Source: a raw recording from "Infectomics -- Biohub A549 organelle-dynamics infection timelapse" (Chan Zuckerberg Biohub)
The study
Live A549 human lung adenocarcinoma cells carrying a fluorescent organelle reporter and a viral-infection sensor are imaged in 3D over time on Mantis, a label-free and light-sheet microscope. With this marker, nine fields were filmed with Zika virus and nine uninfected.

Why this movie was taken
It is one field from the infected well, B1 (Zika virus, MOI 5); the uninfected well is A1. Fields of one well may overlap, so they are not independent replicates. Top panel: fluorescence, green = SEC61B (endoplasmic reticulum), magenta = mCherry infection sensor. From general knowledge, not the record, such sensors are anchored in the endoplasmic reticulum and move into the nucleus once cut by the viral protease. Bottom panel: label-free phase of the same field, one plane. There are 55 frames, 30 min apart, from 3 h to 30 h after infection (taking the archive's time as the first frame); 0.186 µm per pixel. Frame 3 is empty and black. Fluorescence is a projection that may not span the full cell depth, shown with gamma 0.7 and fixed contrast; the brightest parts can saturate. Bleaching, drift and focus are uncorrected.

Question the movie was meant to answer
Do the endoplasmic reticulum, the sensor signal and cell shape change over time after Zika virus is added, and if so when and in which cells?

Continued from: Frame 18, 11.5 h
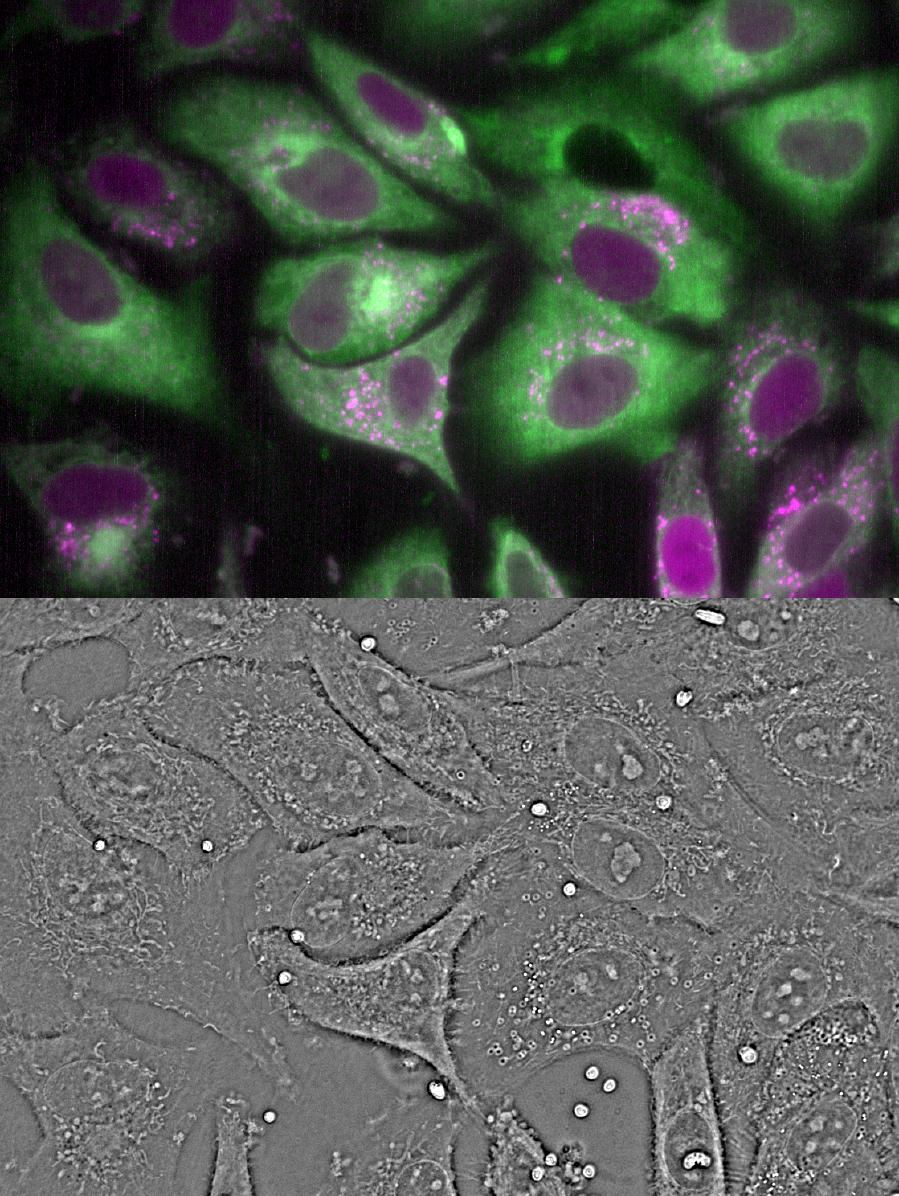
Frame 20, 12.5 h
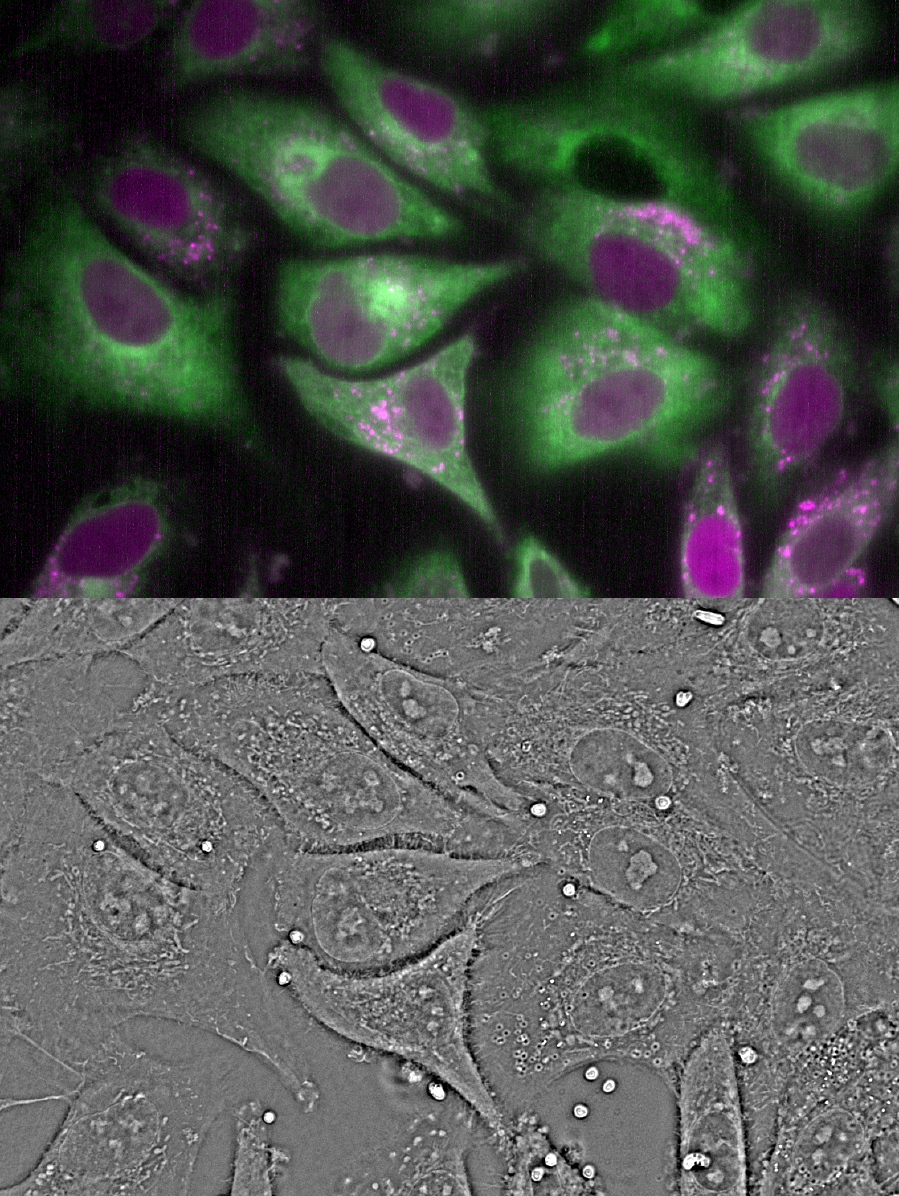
The leaf-shaped cell keeps its dense ER patch beside the nucleus through 12.5 h, so it outlasts the upper right cell's brief nuclear notch. The patch is softer and has not grown; an early viral factory and ER crowded around the centrosome remain equally possible. Its upper neighbour also keeps its ER ring. The lower left cell's mass fades at 12 h and is then nearly lost at the field edge as its nucleus elongates and moves, so it can no longer be followed reliably.

Nuclear mCherry now exceeds the cytoplasm in most cells that carry the sensor: about twofold in the spindle and right-margin cells, and 1.2- to 1.6-fold in the slender upper, star-shaped, brightest and central cells. The leaf-shaped cell and its upper neighbour lag, at about equal levels, so ER gathering does not mark the cells with the most released sensor. Uninfected nuclei at this time hold about half to two thirds of their cytoplasmic level, which makes viral cleavage the best explanation.

The slender upper cell shows how transient ER crowding can be: a dense marginal knot breaks up by 12 h and is gone at 12.5 h as the cell broadens, suggesting a temporary fold or thick edge. The cell below the leaf-shaped one keeps its upper arm until 12 h, then withdraws it, while the leaf-shaped cell re-extends its tip. Many cells shift the same way by unequal distances past stationary debris, suggesting real crawling.

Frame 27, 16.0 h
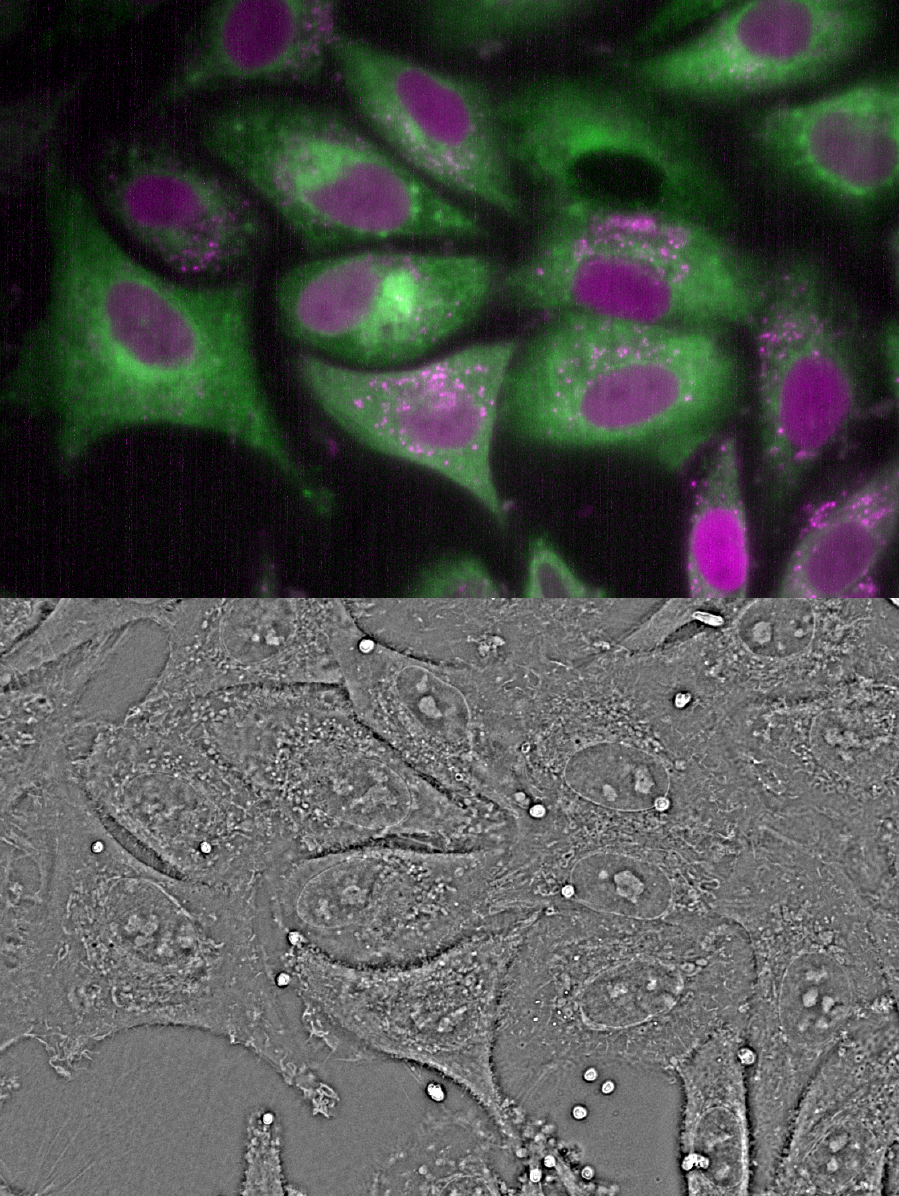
The leaf-shaped cell now has the strongest case for lasting ER reorganisation. Its dense SEC61B mass beside the nucleus persists throughout, opens around a darker hollow at 14 to 15.5 h, and is compact and bright again by 16 h. Meanwhile the nucleus narrows away from it and the cell withdraws its tip and rounds its end. Zika factories could gather ER this way, but ER crowded around the centrosome during retraction remains possible. In the cell directly above it, the earlier ER ring fills into a broad patch that stays seated against its nucleus. The upper right cell's nucleus is notched by ER again, and small SEC61B-bright bodies line its envelope by 15.5 to 16 h.

mCherry keeps accumulating in all the sensor-bearing nuclei that can be followed. By 16 h they hold about 1.4 to 3 times their cytoplasmic level, highest in the spindle cell, while the sensor-free nucleus stays dark. Cells with and without an ER mass take part, so most of this field is probably infected, and sensor cleavage does not depend on a visible ER mass.

The central cell's puncta spread from a crescent into a broad band along its flattening nucleus, consistent with vesicle transport. The lower left cell leaves the field, exposing bare substrate.

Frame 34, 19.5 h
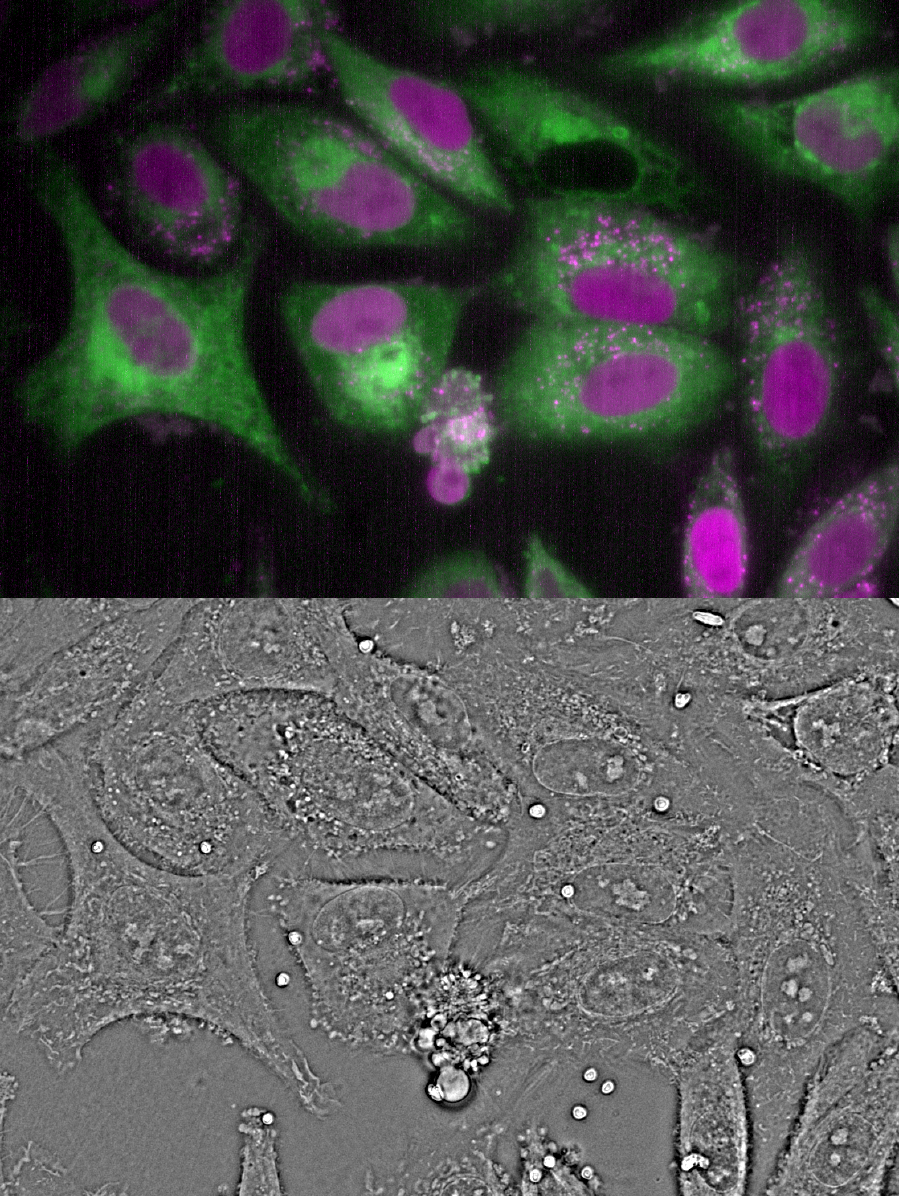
The cell below the leaf-shaped one dies abruptly. It is still spread at 16.5 h, but by 17 h it has rounded into a cluster of blebs, then condenses into a detached-looking remnant. This resembles apoptosis, in which caspases loosen the cortex and actomyosin drives blebbing, although no death marker confirms it. Some blebs hold mCherry with little SEC61B, probably soluble mCherry separated from the ER. The cell had no persistent ER mass, but its nuclear mCherry had climbed to about twice its cytoplasm by 16 h, so it was probably infected, even though one death cannot show that Zika killed it.

The leaf-shaped cell spreads into the freed space while its ER mass enlarges around a small hollow. Growth during spreading weakens the retraction explanation and strengthens the viral-factory one, though a centrosomal ER ring remains possible. The cell above it keeps its ER patch, now seated in a nuclear indentation.

The upper right cell starts to vacuolate. Small phase-clear spaces appear around its nucleus at about 17 h and widen into cavities by 17.5 to 19.5 h, separated by thin SEC61B strands, while ER still notches the nucleus. Nuclear mCherry keeps rising across the field, from about twice the cytoplasm in the leaf-shaped cell to more than four times in the spindle cell.

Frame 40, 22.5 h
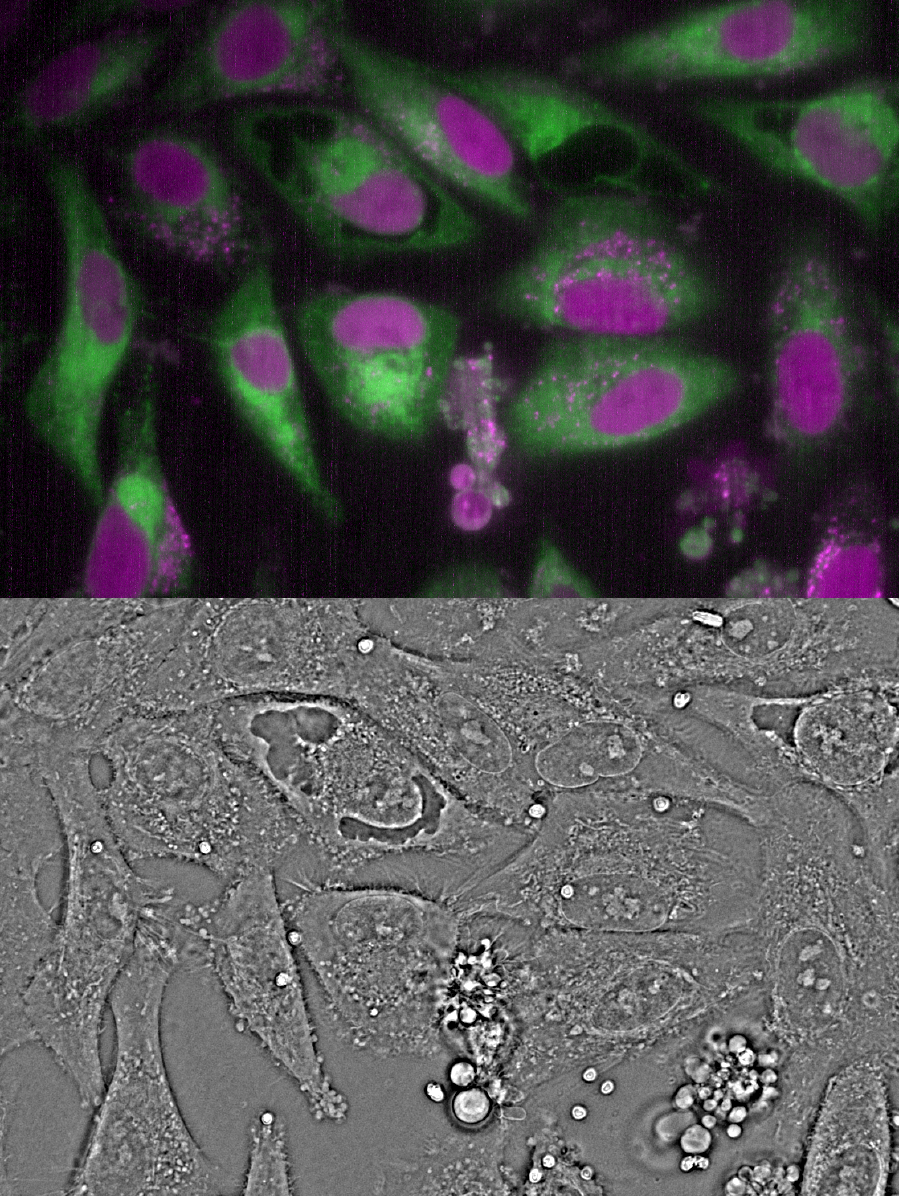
The cells now diverge sharply. The one directly above the leaf-shaped cell vacuolates: small phase-clear spaces appear by 20 h, then merge or swell into large cavities beside its ER patch and nucleus, excluding SEC61B and mCherry. In other cells, Zika causes ER-derived vacuolation and a paraptosis-like death (PMC6971992), which this resembles, although endosomal swelling would look similar. The upper right cell's cavities, open since about 17 h, widen too. Both cells carry high nuclear mCherry, so vacuolation here follows sensor release by many hours.

Two cells die by blebbing: the spindle cell's right neighbour by 21.5 h, then the spindle cell by 22 h. The spindle cell's nuclear mCherry was the highest in the field, over four times its cytoplasm, and disperses into the debris. Sensor release thus preceded this death by about 12 h, without an ER mass.

The large star-shaped cell divides. Its nuclear mCherry escapes at 20 h, presumably at envelope breakdown; it rounds by 20.5 h and splits by 21 h. Daughter nuclei refill by 22 h, so the signal is mobile mCherry, and refilling need not mean new cleavage.

The leaf-shaped cell's ER mass persists, closing its hollow. A cell entering below the daughters has a dense ER mass indenting its nucleus.

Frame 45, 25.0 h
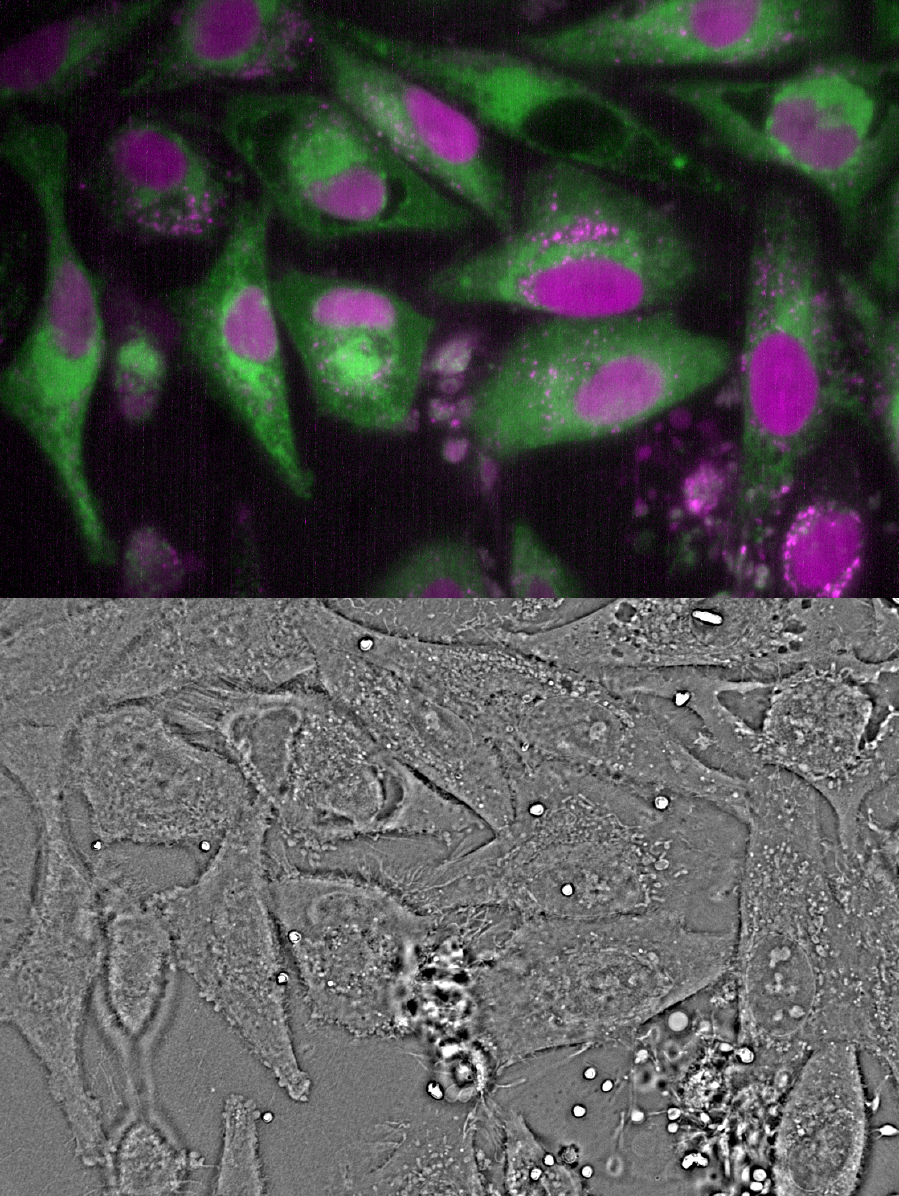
The cell that entered below the earlier daughters divides despite its dense ER mass. It shortens and slips between neighbours by 23.5 h. At 24 h it is rounded, with mCherry spread through it and no compact mass in view, and by 24.5 h it has split in two. At 25 h phase shows a stretched, probably cytoplasmic, link between the daughters, and dense ER has regathered in the upper one. A mass that disperses at mitosis and reforms this fast could be organised by the centrosome. Against that, ER clusters made by Zika in HeLa cells grow and merge normally without microtubules (PMC10754076). The rounded cell also rises partly out of the imaged plane, so the dispersal is provisional.

The vacuolated cell partly recovers: its cavities shrink, especially the crescent around its nucleus, while its ER patch stays. That weakens irreversible paraptosis-like collapse, though not infection.

ER still deeply notches the upper right cell's nucleus. In the leaf-shaped cell the mass reopens around a hollow beside a flattened nucleus. mCherry goes on rising in nearly every surviving nucleus, to about three to five times the cytoplasm, with or without an ER mass. Shrinking nuclei concentrate it, most clearly in the leaf-shaped cell, but cannot explain the accompanying shift from cytoplasm to nucleus.

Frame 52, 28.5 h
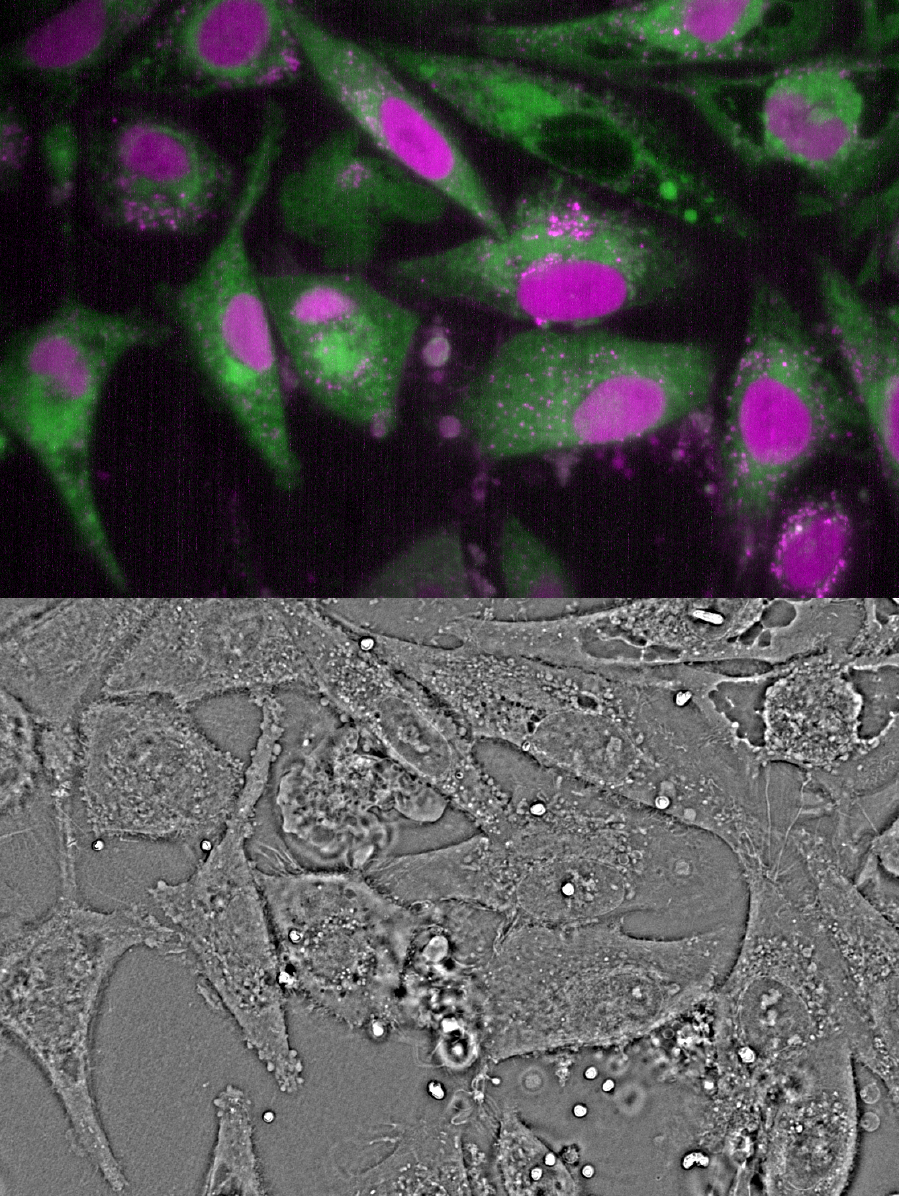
The vacuolated cell above the leaf-shaped one now dies, so the recovery I described at 25 h was only temporary. Its cavity re-forms a crescent around the ER patch and nucleus by 27.5 to 28 h, then at 28.5 h the cell collapses into a lumpy body. Its nuclear mCherry is almost gone while diffuse SEC61B remains. Soluble mCherry escaping as membrane-bound SEC61B stays suggests plasma-membrane rupture. Unlike the earlier blebbing deaths, this resembles lytic, paraptosis-like death, which fits Zika best so far but is not proof.

Vacuolation is also advancing elsewhere: the cell along the upper margin gains larger SEC61B-free cavities, and the upper right cell's apparent vacuoles widen beside its still-notched nucleus. The mCherry-negative cell gathers SEC61B into bright globules in its tail.

The leaf-shaped cell keeps its ER mass as its nucleus shrinks, so its brighter mCherry may partly be compaction. The upper daughter refills its nucleus by 25.5 h, with dense ER alongside, then crawls out of view.

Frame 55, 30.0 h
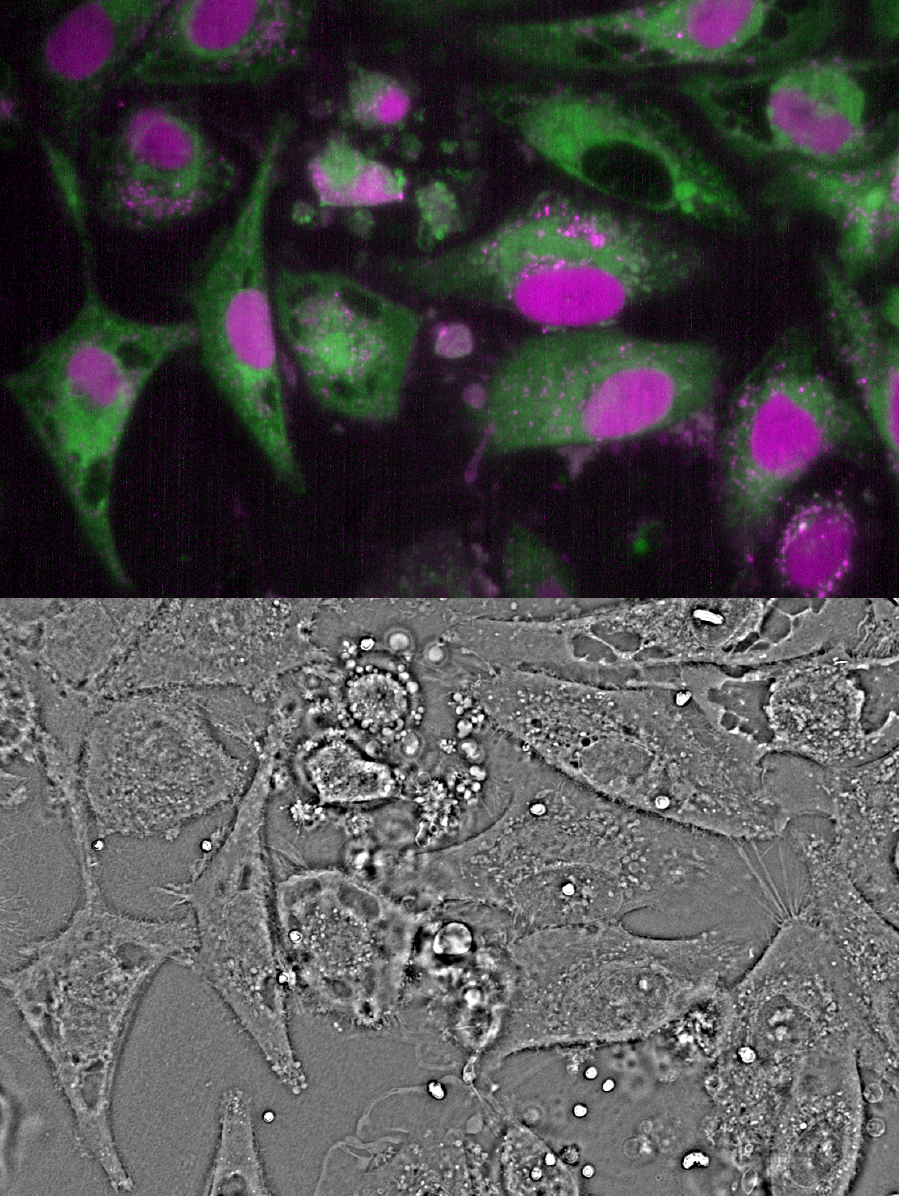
The leaf-shaped cell now vacuolates beside its long-lived ER mass. Its nuclear mCherry drops by 29 h and is almost indistinct by 30 h, while SEC61B remains and peripheral cavities open. Its upper neighbour also vacuolated and lost nuclear mCherry before or during collapse, so this cell may be following the same path; leakage through damaged membranes would fit, though focus could contribute. The long-tailed cell to its left gains cavities from 29 h, and the narrow cell between them shows small ones by 30 h.

The collapsed neighbour fragments by 29 h. The slender upper cell, intact then, becomes blebbing bodies by 29.5 h, having had bright nuclear mCherry without obvious vacuoles or an ER mass. This resembles the spindle cell's probable apoptosis; their mingled debris cannot be assigned securely.

Nuclear mCherry is the most general sign of infection here. Intact sensor-bearing nuclei end at roughly four to six times their cytoplasm, whereas uninfected nuclei at 30 h still hold only about half. Vacuolation is later and patchier, and large cavities of this kind are not seen in uninfected fields. What a cell does after sensor release still varies: the bright central cell survives without large vacuoles.

